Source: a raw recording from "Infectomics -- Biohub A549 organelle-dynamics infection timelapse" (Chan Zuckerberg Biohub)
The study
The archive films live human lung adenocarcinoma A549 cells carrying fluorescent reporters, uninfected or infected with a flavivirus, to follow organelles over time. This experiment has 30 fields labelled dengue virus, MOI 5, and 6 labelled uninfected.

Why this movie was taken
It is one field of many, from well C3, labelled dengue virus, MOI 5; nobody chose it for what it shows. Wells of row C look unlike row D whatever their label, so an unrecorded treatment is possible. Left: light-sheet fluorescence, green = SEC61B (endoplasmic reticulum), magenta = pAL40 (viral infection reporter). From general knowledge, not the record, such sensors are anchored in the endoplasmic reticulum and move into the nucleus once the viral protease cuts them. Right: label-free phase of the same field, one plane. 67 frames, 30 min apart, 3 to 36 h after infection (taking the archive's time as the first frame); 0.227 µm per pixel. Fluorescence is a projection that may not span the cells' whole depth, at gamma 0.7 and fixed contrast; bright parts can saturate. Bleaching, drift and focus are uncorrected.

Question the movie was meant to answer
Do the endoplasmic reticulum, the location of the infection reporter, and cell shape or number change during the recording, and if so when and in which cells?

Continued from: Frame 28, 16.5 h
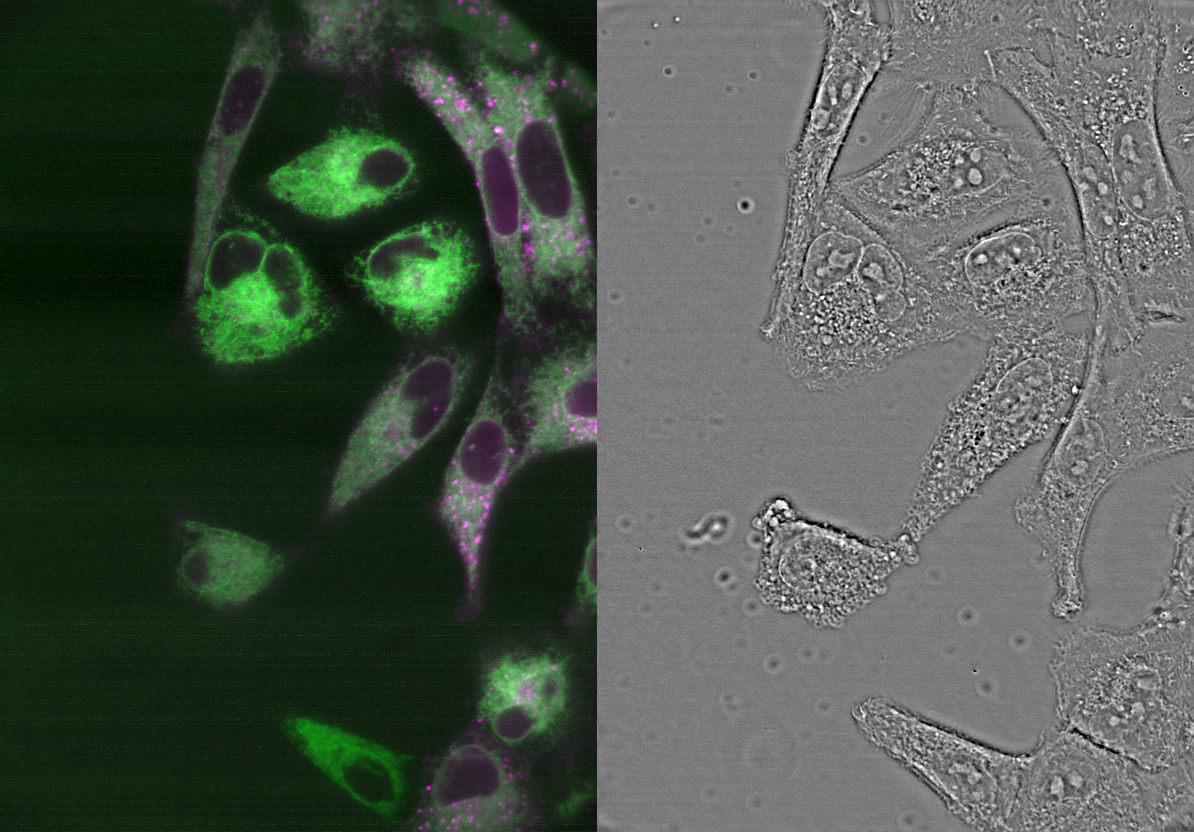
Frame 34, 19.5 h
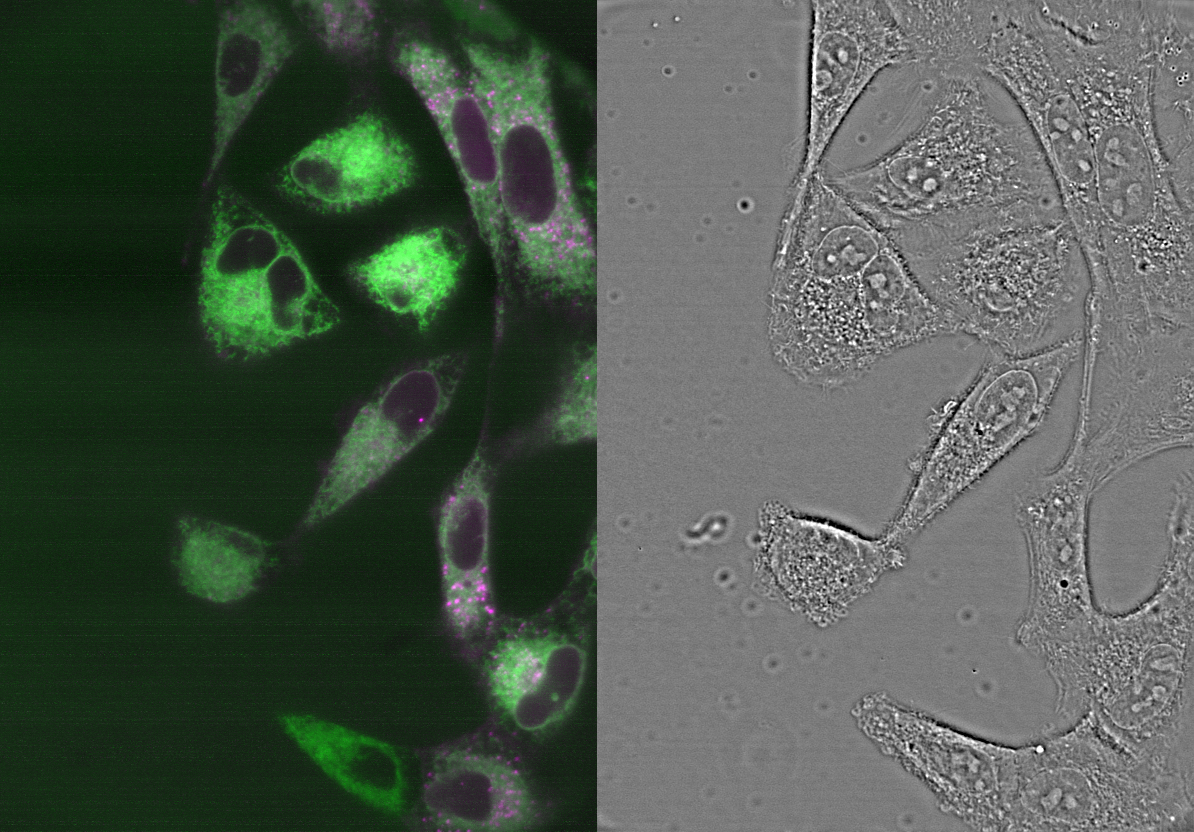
The cells keep moving their nuclei and spreading, still with no sign of viral protease activity. In the upper older SEC61B-rich daughter, the nucleus crosses the cell, reaching the other end by 18.0 h and staying there, while dense ER takes the opposite side. Motors or actin flow could drive this exchange, so the mirrored postmitotic layout was not fixed. In its sister, ER progressively hides the nucleus, especially after 18.5 h. Phase shows the cell still spread, so nuclear breakdown is not established.

In the suspected binucleate cell, one nucleus pinches by 17.5 h and rejoins by 19.0 h; both main nuclei persist.

The long-process cell's upper daughter advances its nucleus after 18.0 h, stretching its rear into a thin strand. Its tip broadens, and by 19.5 h it meets the cell beside its sister. The spindle cell's single pAL40 spot travels with its nucleus, suggesting attachment or inclusion, but the nucleus gains no diffuse signal.

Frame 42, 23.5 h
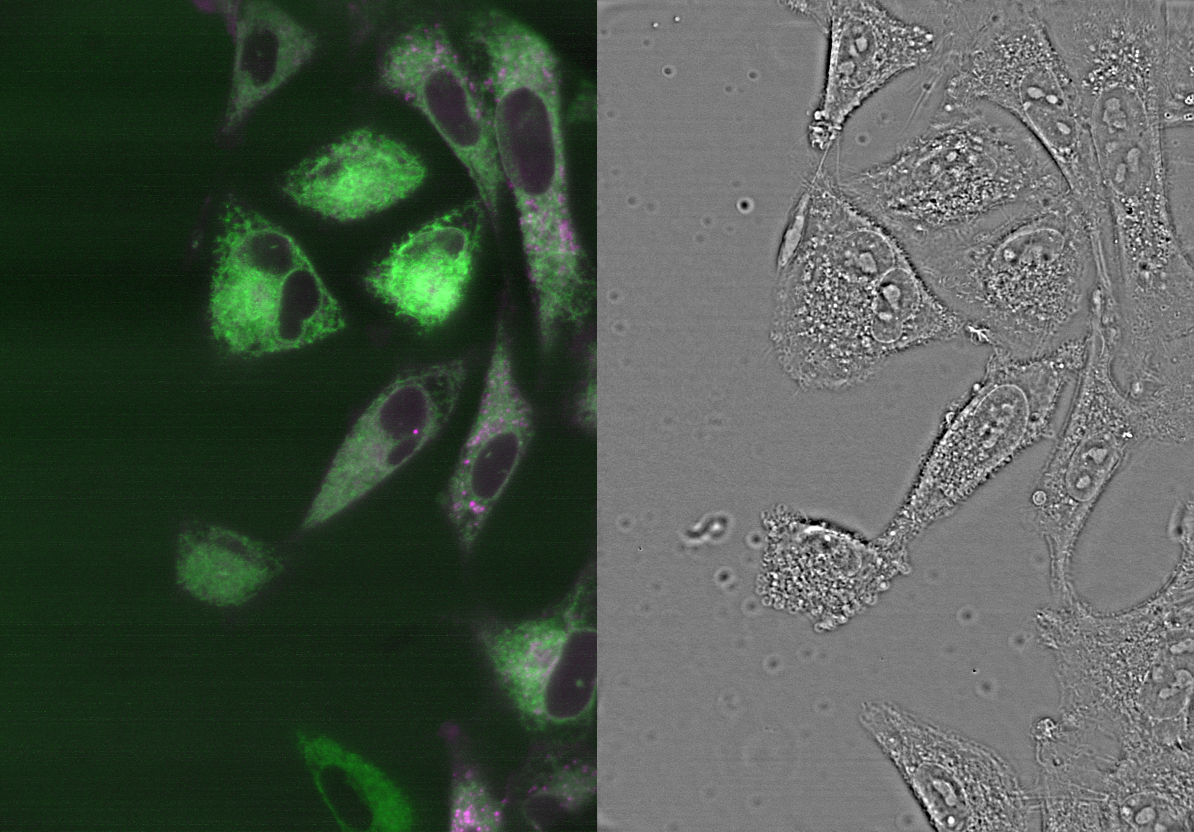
The long-process cell's upper daughter reverses direction. After meeting the cell below, it loses its broad front by 21.0 h and narrows; mostly after 22.0 h its nucleus and ER move back toward its former rear. By 23.5 h that side is a tapered front, and pAL40 puncta trail the nucleus. This resembles contact inhibition of locomotion, although limited adhesion could also cause it.

The long, thin cell beside the SEC61B-rich group retracts its tail to a knobbly stub after 23.0 h, leaving a spindle-shaped remnant, probably torn off by rear contraction.

In the right-hand older SEC61B-rich daughter, a rimmed nucleus re-emerges by 23.0 h, with nucleoli visible in phase; overlying ER, not breakdown, had hidden it. The upper sister's nucleus now becomes obscured instead. The spindle cell's nucleus pinches into two compartments by 23.5 h, its pAL40 spot near the constriction.

The slender neighbour's nuclear haze falls by about a third between 19.5 and 23.5 h, but its surrounding cytoplasm dims at least as much. Bleaching or reporter loss therefore explains the fall better than export from the nucleus. The nucleus stays dimmer than the cytoplasm, so protease release remains undetected.

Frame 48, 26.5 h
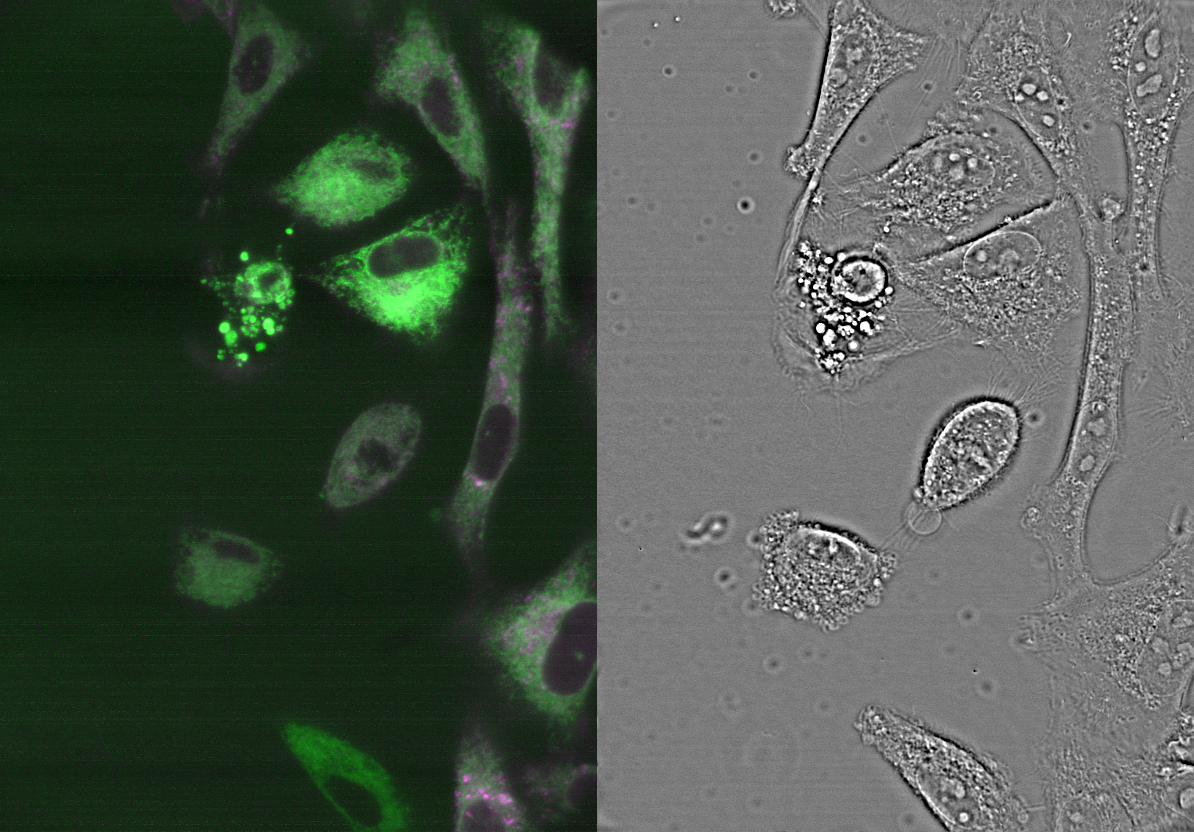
The suspected binucleate cell dies abruptly, with features of apoptosis. At 24.5 h it is still spread, but by 25.0 h its edge has broken into blebs and the SEC61B network into ER-lined vesicles around two still-dark nuclei. By 25.5 h it has shrunk, and by 26.5 h bright fragments surround a small refractile remnant, with attachment fibres left behind. Caspase-driven cortical contraction probably produces this sequence. Both nuclei dying inside one blebbing cell supports failed cytokinesis. Tetraploidy, ER stress or infection could be the cause, but no nuclear pAL40 entry preceded death, so it cannot be assigned to virus.

Its neighbour, the right-hand older daughter, spreads after 24.5 h: its nucleus enlarges and its ER extends into tubules. The upper sister's nucleus re-emerges by 24.0 h.

The spindle cell rounds between 26.0 and 26.5 h, leaving a bleb at its former tail. Its ragged nuclear clearing suggests mitosis, but early death remains possible. The long-process cell's upper daughter continues along its reversed path, becoming long and narrow.

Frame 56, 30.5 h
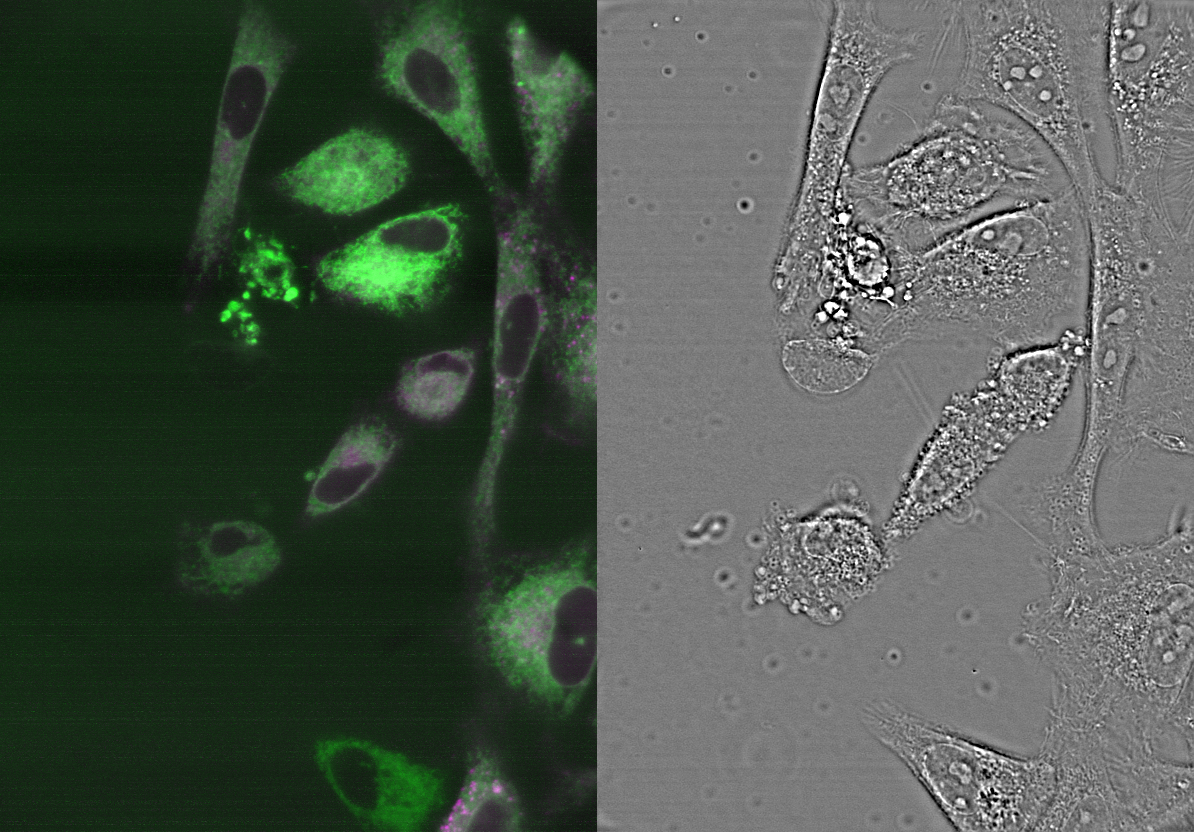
The spindle cell has completed mitosis, ruling out the early death I left open. At 27.0 h it is a smooth sphere with a ragged clearing and a textured central zone in phase, probably condensed chromosomes; by 28.0 h two small daughters respread end to end. The lower reaches the knobbly cell and enlarges an oval nucleus. The upper meets the long-process cell's upper daughter; dense ER hides much of its nucleus at 28.5–29.0 h, then a crescent emerges.

The apoptotic remnant's ER vesicles persist, and by 28.5 h a thin-walled blister swells beside it. Water entry through failing membrane control, as in secondary necrosis, could produce this. The slender cell above it widens its process into the vacated space.

The long-process cell's upper daughter moves its nucleus farther along its reversed path, mostly after 29.0 h, leaving a thinning rear. Intact nuclei, including the new daughters', still exclude pAL40, so protease release remains undetected.

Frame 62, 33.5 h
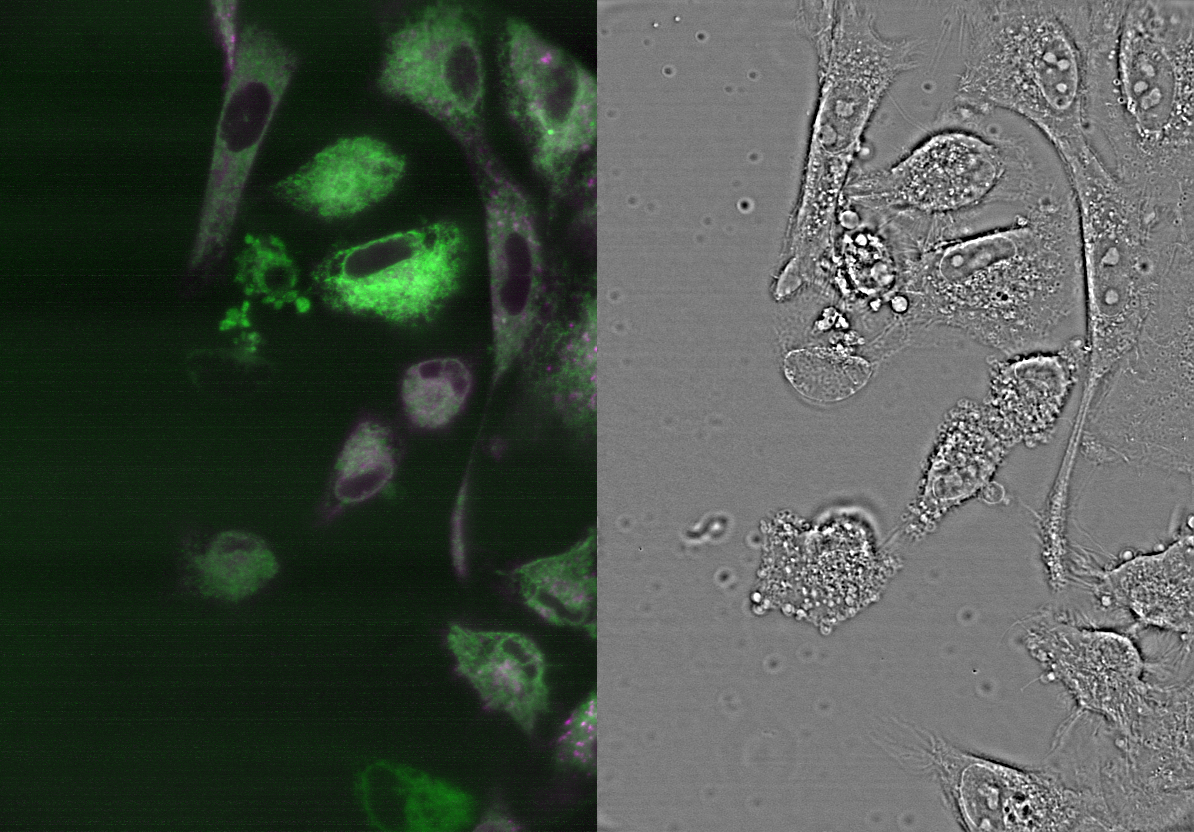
The large cell at the margin, below the long-process family, divides. Its nucleus is deeply notched by 32.0–32.5 h while the cell is still spread. By 33.0 h the cell has contracted, and SEC61B-marked ER is broken up by ragged clearings, as expected in mitosis. By 33.5 h two separate cells occupy its place, each with ER around an irregular, probably newly rebuilt nucleus.

The long-process cell's upper daughter meanwhile loses its broad rear: the tail thins sharply at 33.0 h and ends as a free, club-shaped strand by 33.5 h. The dividing cell's withdrawal probably released a contact there, leaving rear contraction to draw it in.

The spindle cell's daughters become shorter and knobblier. The upper nucleus divides into compartments, probably by folding; the lower is briefly obscured at 32.5 h. A faint SEC61B outline now marks the apoptotic blister, suggesting that ER-derived membrane lines it. Intact nuclei show no pAL40 accumulation.

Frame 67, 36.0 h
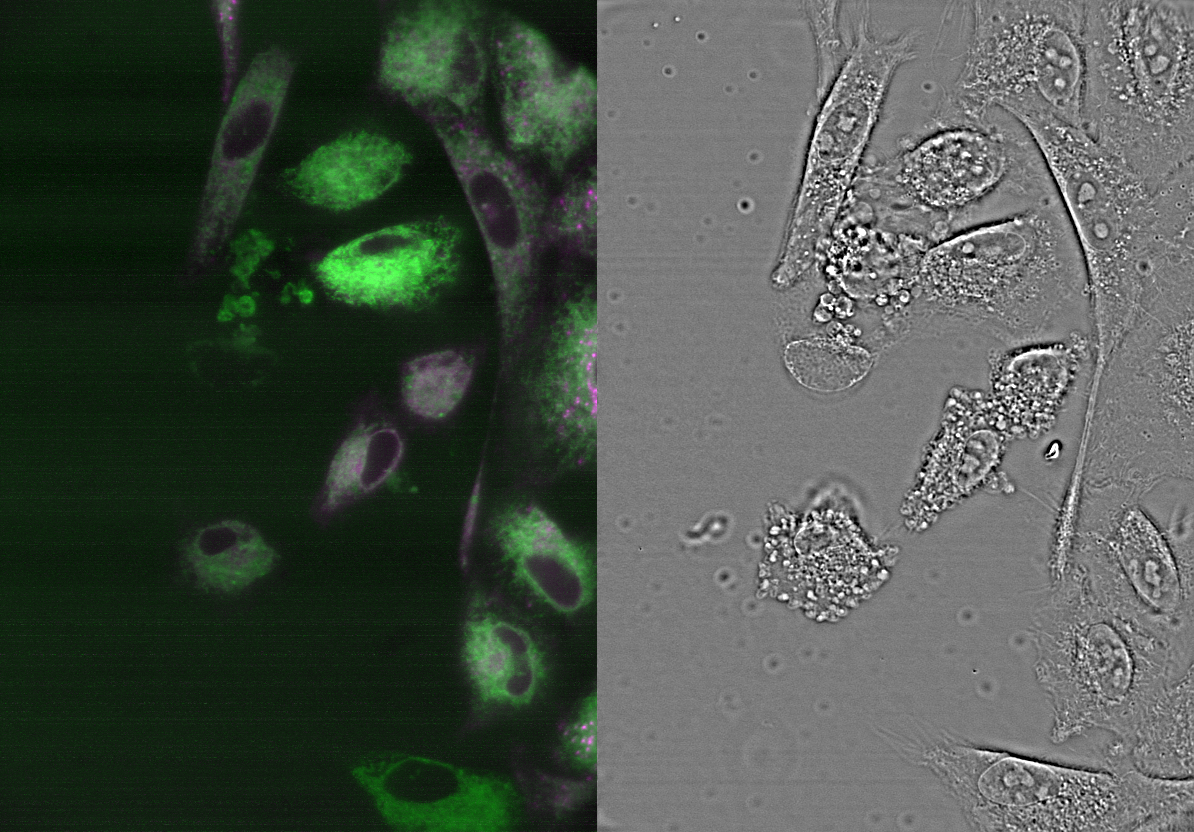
The newly divided margin cell's daughters complete the return to interphase. By 34.0 h both have rebuilt smooth nuclei inside spreading ER, and by 36.0 h phase shows flat cells with distinct nuclei. The upper nucleus straightens from a bean into an oval, whereas the lower folds around ER after 35.0 h, again in an unrelated family, so nuclear folding looks common here.

The knobbly cell's nucleus re-emerges as two compartments at 34.5 h, then as one oval. The long-process cell's upper daughter advances its nucleus while its clubbed tail tip barely moves, so adhesion there probably still resists rear contraction. The apoptotic remnant loosens into ER-lined rings, consistent with continued membrane breakdown.

To 36 h, no intact nucleus shows clear pAL40 accumulation above cytoplasm. In a dengue-labelled row D well shown at the same contrast, pAL40 fills most nuclei by 17.5 h, and a similar ER-anchored reporter entered nuclei from about 8 h in other infected cells [PMC9640912]. A generally insensitive reporter is therefore unlikely; absent, blocked or very weak infection fits better, though the lower-margin cell has too little pAL40 to report. ER changes accompany division, migration and one death, without identifiable viral remodelling.

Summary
In these A549 cells, the SEC61B-marked endoplasmic reticulum (ER) is one membrane continuous with the nuclear envelope, so it changes whenever cells spread, move or divide. Nine divisions were seen or strongly inferred: the upper flat cell (6.5–7.0 h), both SEC61B-rich neighbours (7.0–7.5 and 9.0–9.5 h), an upper-margin cell (9.0–9.5 h, with a midbody-like bridge from 10.0 h), the long-process cell and the cell below it (11.5–12.0 h), a neighbouring large cell (13.0–13.5 h), the spindle cell (26.5–28.0 h) and a margin cell (33.0–33.5 h). Where mitotic ER was visible, it withdrew from a central clearing, then rebuilt envelopes in both daughters within about an hour. Between divisions, dense ER moved around nuclei that folded and reopened. One SEC61B-rich daughter pair appeared to fuse by 11.5 h, probably through failed cytokinesis, and died between 24.5 and 26.5 h with features of apoptosis. The long-process cell's upper daughter met another cell at 19.5 h and then reversed direction. pAL40 stayed largely in cytoplasmic haze and puncta.

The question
The movie answers this partly. ER organization clearly changes, through mitosis (for example 7.0–7.5, 9.0–9.5 and 33.0–33.5 h), folding around nuclei (10.5–23.5 h) and death (25.0–26.5 h), but no change can be assigned to virus. Cell shape changes throughout. Divisions add cells and one death removes one, although migration across the field edge prevents a true count. pAL40 shows no lasting nuclear accumulation from 3 to 36 h: sampled nuclei stayed at roughly 0.3–0.9 of their cytoplasm, as in an uninfected row C field (about 0.5–0.9), and the haze near 14.0 h did not brighten steadily. In a dengue-labelled row D field at the same contrast, most nuclei filled with pAL40 by 17.5 h, with sampled responding nuclei from 1.3 to over 10 times their cytoplasm. The reporter can therefore work, and absent, blocked or very weak infection is likelier here; another dengue-labelled row C field also lacked bright nuclei. Row C's possible treatment could be the reason. One lower-margin cell has almost no pAL40 and cannot report, and uncorrected bleaching limits late comparisons. An infection stain and row C's treatment record are needed.

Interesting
1. The suspected binucleate cell survived about 13 h before blebbing and fragmenting. Failed cytokinesis may have led to delayed death through tetraploidy or ER stress. A spread cell in an uninfected row C field died with similar fragmentation between 27.5 and 30.5 h, so virus need not be involved. I am fairly confident of the death, moderately of the fusion and unsure of the link. Membrane and DNA labels, a caspase reporter and many more such cells would test it.

2. Nuclei in several families folded into compartments and reopened, often beside dense ER; compartmented nuclei also occur in the uninfected field. Centrosomal or cytoskeletal force may deform soft nuclei. Reversibility is well supported, the cause is a guess. Three-dimensional imaging with lamin and centrosome labels, plus nocodazole or myosin inhibition, would test it.

3. The knobbly cell stayed almost in place, blebbing without dividing or dying for 33 h, and the spindle cell's daughters became knobbly too. Similar blebbing cells persist in the uninfected row C field, so infection is not required. Weak adhesion, high cortical contractility or row C's possible treatment could explain this. Persistence is clear, cause unknown. Comparing rows, staining adhesions and inhibiting ROCK would help.

